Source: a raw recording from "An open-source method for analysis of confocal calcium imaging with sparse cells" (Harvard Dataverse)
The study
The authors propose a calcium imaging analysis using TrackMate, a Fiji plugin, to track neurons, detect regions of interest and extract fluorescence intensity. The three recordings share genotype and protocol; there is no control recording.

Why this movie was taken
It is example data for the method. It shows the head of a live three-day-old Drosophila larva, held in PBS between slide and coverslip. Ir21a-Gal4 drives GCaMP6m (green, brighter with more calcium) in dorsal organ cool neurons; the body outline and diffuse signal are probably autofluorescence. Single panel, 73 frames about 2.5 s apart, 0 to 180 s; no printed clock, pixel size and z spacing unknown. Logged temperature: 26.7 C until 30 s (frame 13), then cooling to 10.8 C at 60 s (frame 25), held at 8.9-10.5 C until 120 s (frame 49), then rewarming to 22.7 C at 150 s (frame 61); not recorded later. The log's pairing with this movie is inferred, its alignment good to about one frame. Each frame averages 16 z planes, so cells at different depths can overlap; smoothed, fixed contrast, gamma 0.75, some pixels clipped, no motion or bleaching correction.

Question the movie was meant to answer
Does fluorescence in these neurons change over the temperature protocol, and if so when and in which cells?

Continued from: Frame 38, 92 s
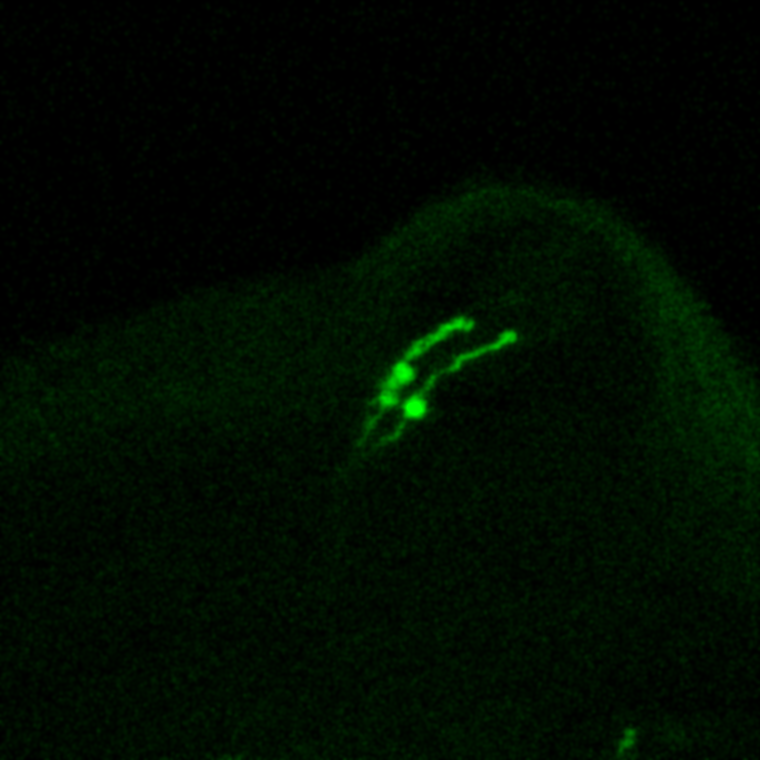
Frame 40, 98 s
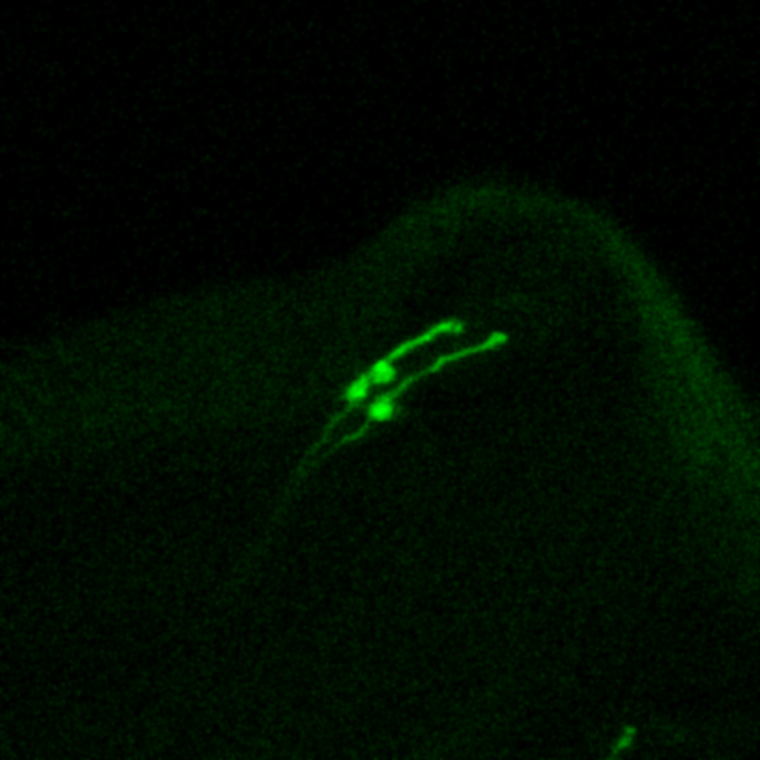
The cool neurons keep calcium high well into the cold hold, while the head reverses the movement seen at 92 s. By 95 s the rear upper body is bright again, and it stays so at 98 s, now well separated from its neighbour. Its quick recovery as the cells swing back supports rolling through focus over adaptation, since the log shows no new cooling that would re-excite one cell.

The lower and rear bodies retreat several times farther than the dendritic endings, while the forward upper body moves less, so the tissue probably rotates or shears as it relaxes. The lower dendrite straightens and its end-to-end span grows by roughly a fifth, the upper by under a tenth, which suggests the 92 s posture also bent or tilted the lower dendrite. The lower dendrite dims slightly, as stretching would predict.

The distant axons return into view with the backward movement, again favouring focus. The two upper strands merge once more, so their separation depends on viewing angle, but three clear bodies keep the count at three.

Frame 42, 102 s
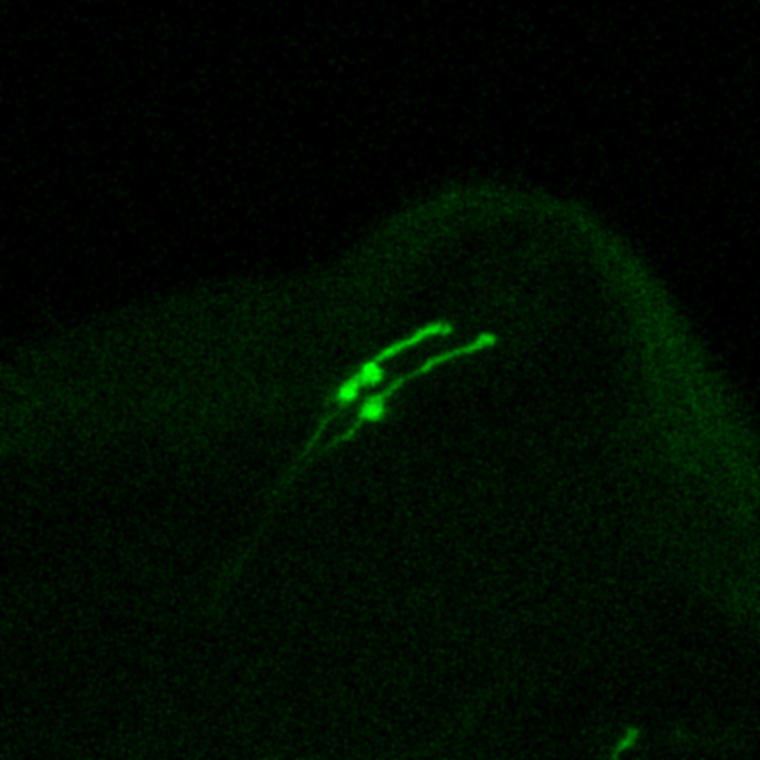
The cool neurons keep calcium high about 40 s into the cold hold. GCaMP6m stays strong in all three bodies, both dendrite tracks and their endings, with no dimming from 98 to 102 s beyond frame-to-frame flicker. A slow decline shows over the longer run, however: at 102 s the lower dendrite is about a quarter dimmer, and its ending about a fifth dimmer, than at 42 s, when that dendrite was stretched to the same length in a similar posture. This is probably slow adaptation, although bleaching or a small depth difference could contribute.

The head draws farther backward from 98 to 102 s, but now dendritic endings and cell bodies retreat by similar amounts, and the head outline recedes with them. The dendrites barely change length. Anchorage at the dorsal organ therefore still fits, but the organ itself is movable: earlier movements deformed the tissue behind it, whereas this one carries organ and neurons together. The probable opposite dorsal organ ending hardly shifts, so the movement is one-sided, probably a slight turn.

The axons straighten behind the retreating bodies, where simple pushing should slacken them, suggesting that tissue farther back pulls too, or that their tilt changes. The bridge from the rear upper body to its neighbour is clear again, supporting a dendrite passing beside that cell.

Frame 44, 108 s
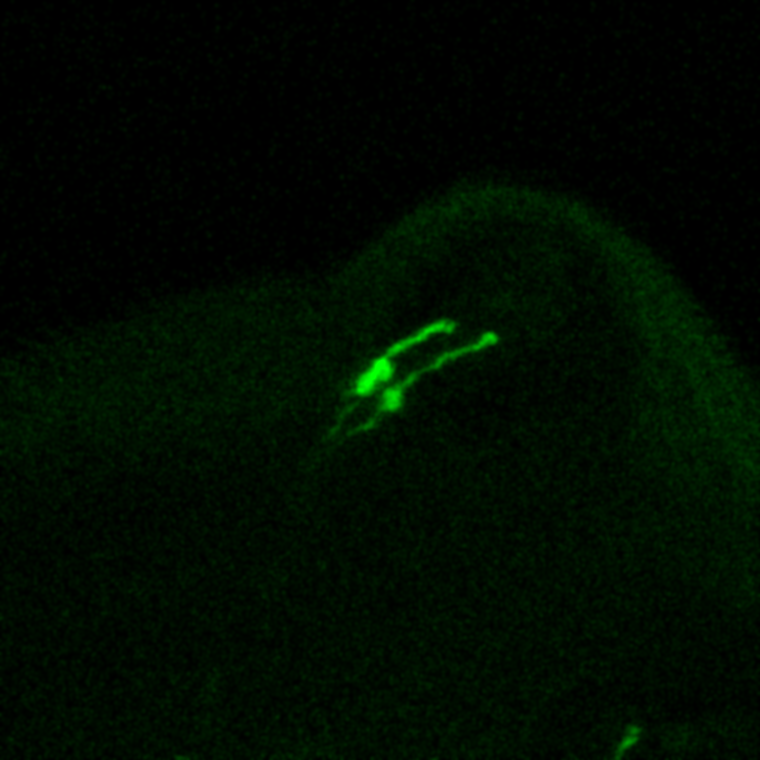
The cool neurons still hold calcium high about 48 s into the cold hold; the clear change is another forward movement of the head tissue. Nothing shifts noticeably until 105 s, then within one frame the lower and rear upper bodies move forward about twice as far as the forward upper body, while the dendritic endings stay nearly still. The lower dendrite's span shortens by roughly 15% and the upper by under 10%, reversing the unequal stretch seen at 98 s. The tissue behind the dorsal organ therefore probably shears as it contracts, carrying the cells farthest from the anchorage most.

The rear upper body presses against its neighbour, hiding the bridge between them. The lower body dims while the upper pair stays bright. Because this comes with the movement, altered depth is likelier than one cell adapting, though a single frame cannot exclude it. The distant axon fades again, as in earlier forward movements, favouring focus loss over halted spiking.

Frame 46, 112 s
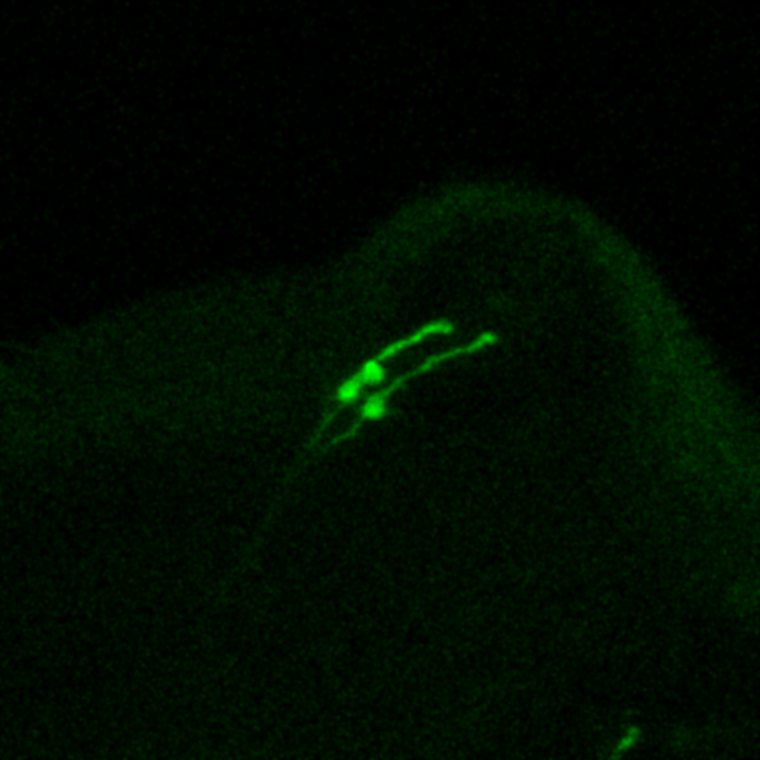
The cool neurons still hold calcium high about 52 s into the cold hold, but the lower cell is slowly losing some. At 112 s it is back in the posture it had at 105 s, with the same dendrite length, yet its dendrite is roughly 15-20% dimmer and its cell body and ending slightly dimmer. Movement cannot explain that easily, so slow adaptation is likely, with bleaching as an alternative. The body does recover part of the drop seen at 108 s as it swings back, so depth explains some of that dip but not all.

The head tissue relaxes in two steps. By 110 s the cell bodies retreat but the dendritic endings advance slightly, so the dendrites are stretched from both ends: the lower spans roughly a fifth more than at 108 s, the upper less. By 112 s endings and bodies slip backward together with little further change in span. The dorsal organ and the tissue behind it can therefore move in opposite directions or together, probably through separate muscle pulls. The probable opposite-side ending stays still, so the motion is again local.

The three bodies separate, and the distant axon reappears, again in step with retreat.

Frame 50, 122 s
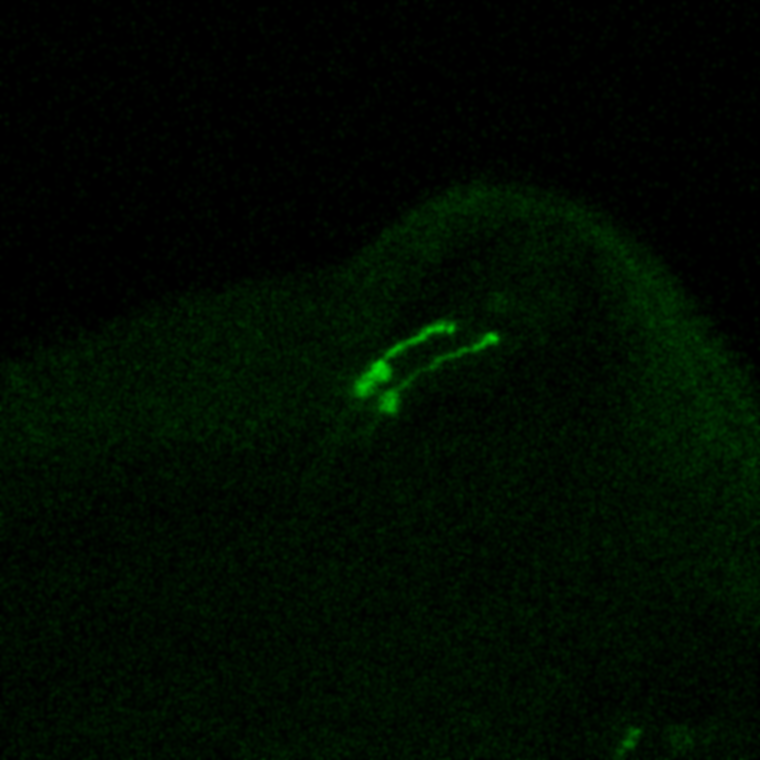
The cool neurons begin to switch off as the logged rewarming starts at about 120 s. Until then calcium stayed high but was sagging: at 118 s the lower dendrite is about half as bright as at 42 s at the same length, with smaller losses in its ending and in the upper dendrite's. At 120 s the axons fade by about 40% and the lower and rear upper bodies by about a tenth while the cells stay in place, so this fading, unlike earlier axon losses, does not need a forward movement; reduced spiking is probable, though a depth shift remains possible. By 122 s GCaMP6m dims clearly in all three cell bodies, both dendrite shafts and the probable opposite-side ending, without comparable dimming of surrounding tissue. The lower dendrite's ending has not yet dimmed. Warming probably closes the Ir-dependent channels, so calcium extrusion overtakes entry.

The head also pulls forward, shortening the lower dendrite's span by about a tenth. Packing should brighten it, so its dimming favours calcium loss, although movement through focus may contribute.

The fall is fast compared with the slow sag before it. This weakens my earlier suggestion that slow decay near 10 °C sustained the cold-hold signal: continuing calcium entry is likelier.

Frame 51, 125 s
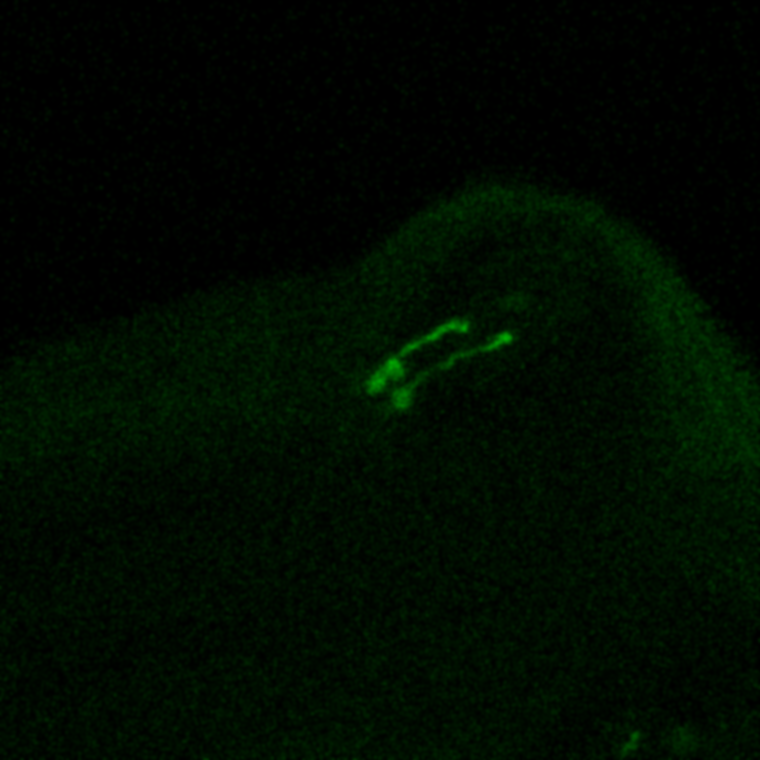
The cool neurons keep switching off about 5 s into the logged rewarming, which confirms the fall suspected at 122 s. GCaMP6m dims further in all three cell bodies, both dendrite tracks and the probable opposite-side ending, while the diffuse signal of the surrounding tissue hardly changes. The head slides forward almost as one piece, carrying endings and bodies by similar distances with little change in dendrite span, so packing or stretch cannot explain the loss; a depth shift could still add to it.

If warming is roughly steady, the temperature is still only about 11-13 °C, close to values at which calcium stayed high late in the cooling ramp. The neurons therefore probably respond to the direction of temperature change, not cold alone, with warming closing Ir-dependent channels.

The lower cell's body and nearby dendrite are now dimmer than its ending, perhaps because spike-driven calcium entry near the soma stops first, though focus or sensor content could produce the same pattern.

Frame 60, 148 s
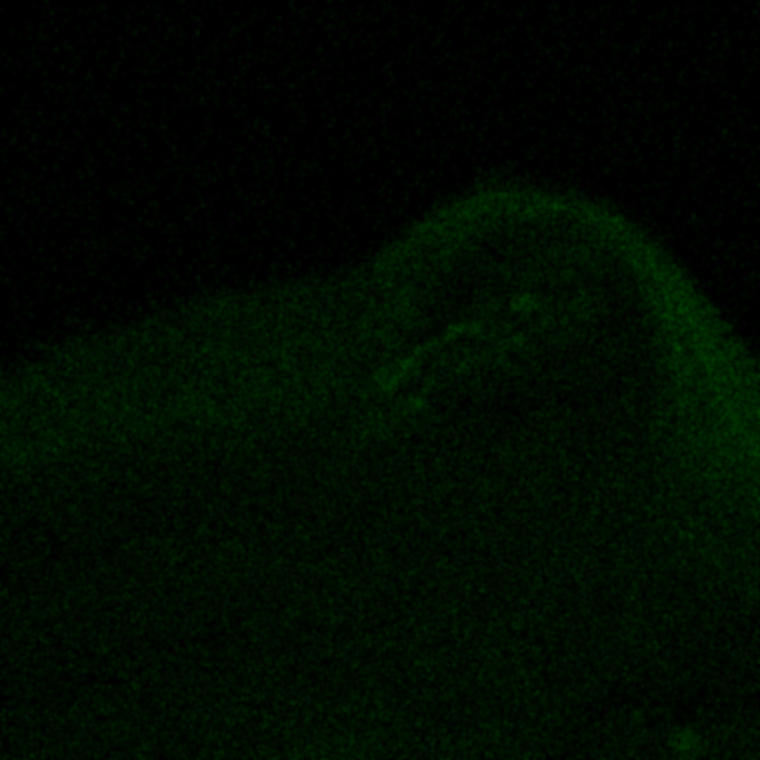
The cool neurons finish switching off as the logged temperature climbs to about 22 °C. GCaMP6m falls steeply by 130-132 s, then more slowly, until by 148 s the cell bodies and dendrites barely stand out from the surrounding tissue. That tissue keeps its signal and the head moves little, so calcium clearance after the warming-induced loss of entry explains the fall better than focus or illumination. The lower cell body ends dimmer than it began, at about a third or less of its contrast at 26.7 °C, although the animal is still cooler than that. This strengthens the case that the cells follow the direction of temperature change and suggests that warming pushes calcium below rest; bleaching of the sensor during the bright phase could give the same undershoot.

The lower dendrite's ending outlasts its cell body and shaft until about 145 s, extending the pattern at 125 s, though the upper dendrite shows no such clear gradient.

The opposite-side ending is lost by about 135 s, consistent with a cool neuron there. A diffuse patch beside it and another ahead of the near dendrites persist; these are probably autofluorescence of the two dorsal organs.

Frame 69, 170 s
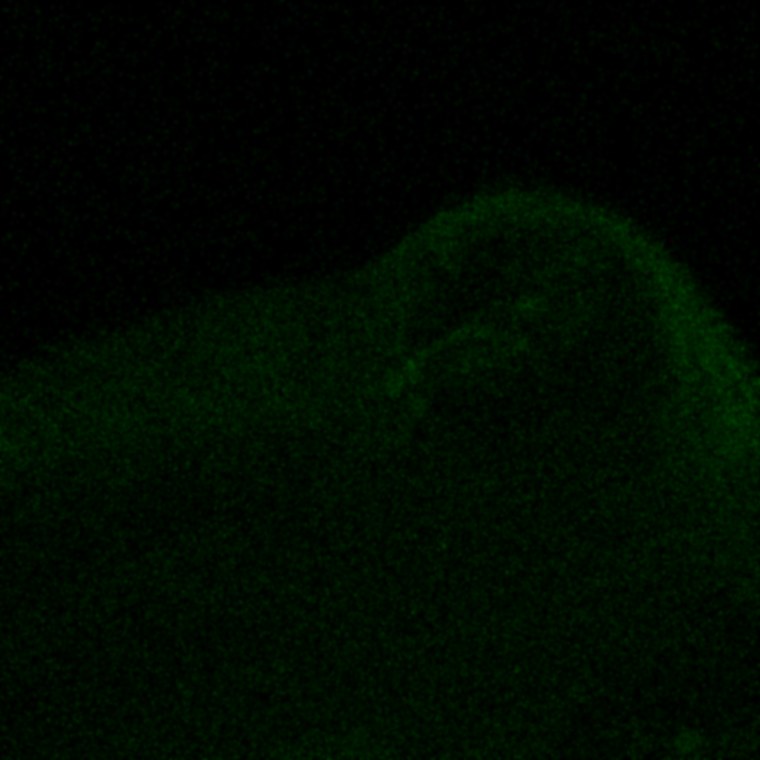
The cool neurons stay quiet, with no rebound or second calcium rise in the 20 s or so after the logged rewarming ends. The log stops at 150 s (22.7 °C), so whether warming continued or the temperature levelled off is unknown; either way, the dim cells give no sign of renewed cooling drive. GCaMP6m remains only slightly above the surrounding tissue in cell bodies and dendrites and clearly below its starting level, and it does not recover over these 20 s. Calcium held below rest or sensor bleached during the bright phase could each explain this; bleaching alone would not explain the steep fall timed to rewarming.

Small head movements continue. The bodies drift back by about 155 s, then advance by 170 s, when three faint, rounded bodies separate: the two upper cells and the lower one. Seeing three at low calcium supports the count of three without relying on their cooling response. Which body looks brightest changes as the head moves, so focus explains this better than one cell reactivating.

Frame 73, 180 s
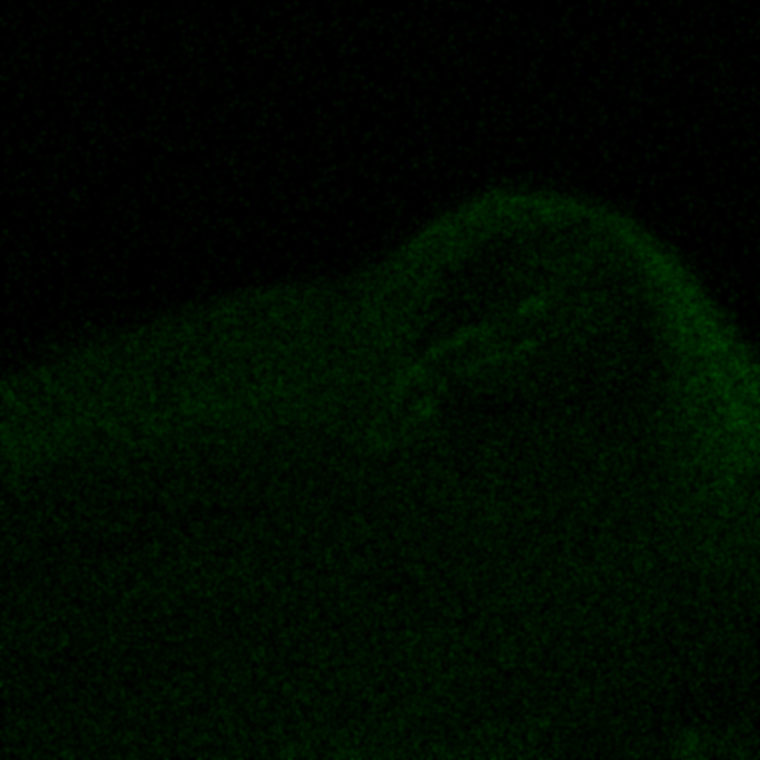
The cool neurons stay quiet to the end of the recording, with no calcium rise through 180 s. All cell bodies and dendrites remain only slightly above the surrounding tissue. The upper pair is clearest at 170 s, blurs by 172 s, reappears at 175 s and is indistinct again by 180 s, when the lower body stands out more. This reversible exchange, with little displacement in the image, fits small depth movements better than cells firing in turn. A faint patch behind the bodies at 172 and 180 s is probably an axon passing through focus.

Over the whole protocol, the lower and rear upper cells brighten as cooling starts, while the forward upper cell brightens only from about 55 s and is full by about 75 s. All three stay bright through the cold hold, with a slow sag clearest in the lower cell's dendrite, and switch off on rewarming, ending below their starting brightness. Off-switching while still cold supports sensitivity to the direction of change, but the sustained hold signal suggests a tonic cold component too. With one recording and no receptor mutant, the Ir21a mechanism remains inferred from other work.

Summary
Dorsal organ cool neurons signal cooling from the larva's head tip: dendrites detect it in internal bulbs near the dorsal organ, and axons carry spikes to the brain. In other work, detection requires Ir21a, Ir25a and Ir93a (PMC4851551, PMC5052030). Three neurons are probably visible in the near dorsal organ, two apparently with bundled dendrites. They were steady until about 28 s. GCaMP6m nearly doubled in the lower cell body by 30 s, as the logged cooling began, and was near the display ceiling by 35 s; the dendritic endings lagged by several seconds and rose mostly between 32 and 40 s. The forward upper cell stayed at rest until about 52 s, then brightened steadily to about 75 s. Calcium stayed high through the cold hold but sagged slowly: at matched posture the lower dendrite was about half as bright at 118 s as at 42 s. It fell from 120-122 s as rewarming began, most steeply until about 132 s, and was near the tissue signal by 148 s, below its starting level. No rebound followed to 180 s. Meanwhile the head repeatedly moved, shortening, stretching and tilting the neurons, so many brief brightness changes probably reflect focus rather than calcium.

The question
Yes: fluorescence changes strongly with the protocol. The signal is low at 0 s, high at 50, 88 and 112 s and low at 180 s, with transitions at 28-40 s and 120-148 s. The lower and rear upper cells rise at the start of cooling, stay high and fall. The forward upper cell rises about 25 s later, at 55-75 s, and falls with the others. An opposite-side ending, probably a cool neuron, brightens in place between 42 and 50 s and follows the fall; whether its late onset is calcium or depth is unclear. The two sister recordings show the same onset by 30 s and the same fall at 120-130 s, and their signal sags by about half during the hold, so the time course is repeatable. Clipping, overlap and motion prevent reliable amplitudes, and without a control or mutant the recordings cannot establish mechanism.

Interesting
First, the forward upper cell responds late. At 65-68 s it is bright in nearly the same posture in which it was dim at 50-52 s, and it keeps brightening through later movements, so calcium explains it better than focus; confidence is moderate. Other work describes one slower B-type cool cell, the most anterior, beside two A-type cells, and finds B-type responses weakened by long exposure to hypertonic solution (PMC11459462). B-type cells there respond from about 26 °C, so an onset near 13 °C is unusually late, and such a cell was not obvious in the sister recordings. Unprojected stacks, a calcium-insensitive red marker and a known solution history would test it.

Second, calcium stays high for about a minute of cold hold with a slow sag, then falls while the animal is probably still near 11-13 °C. Only a subtle decline over a 60-s hold, and a fast drop on warming, were also found in other work (PMC8055001). This suggests a slowly adapting tonic cold signal that warming overrides; confidence is moderate, because bleaching could add to the sag and to the low final level. Longer holds, slow and fast warming, electrophysiology and a bleaching control would test it, with Ir21a mutants to identify receptor dependence.

Third, the dendritic endings lag the cell bodies. They brighten several seconds later on cooling, and the lower cell's ending outlasts its soma during switch-off, until about 145 s. Calcium may enter the cell body first through spike-driven channels and clear more slowly from the ending. Confidence is moderate for the onset lag, which the sister recordings also show in shorter form, and low for switch-off because the upper dendrite shows no clear gradient. Faster ratiometric imaging, with and without spike block, would test this.

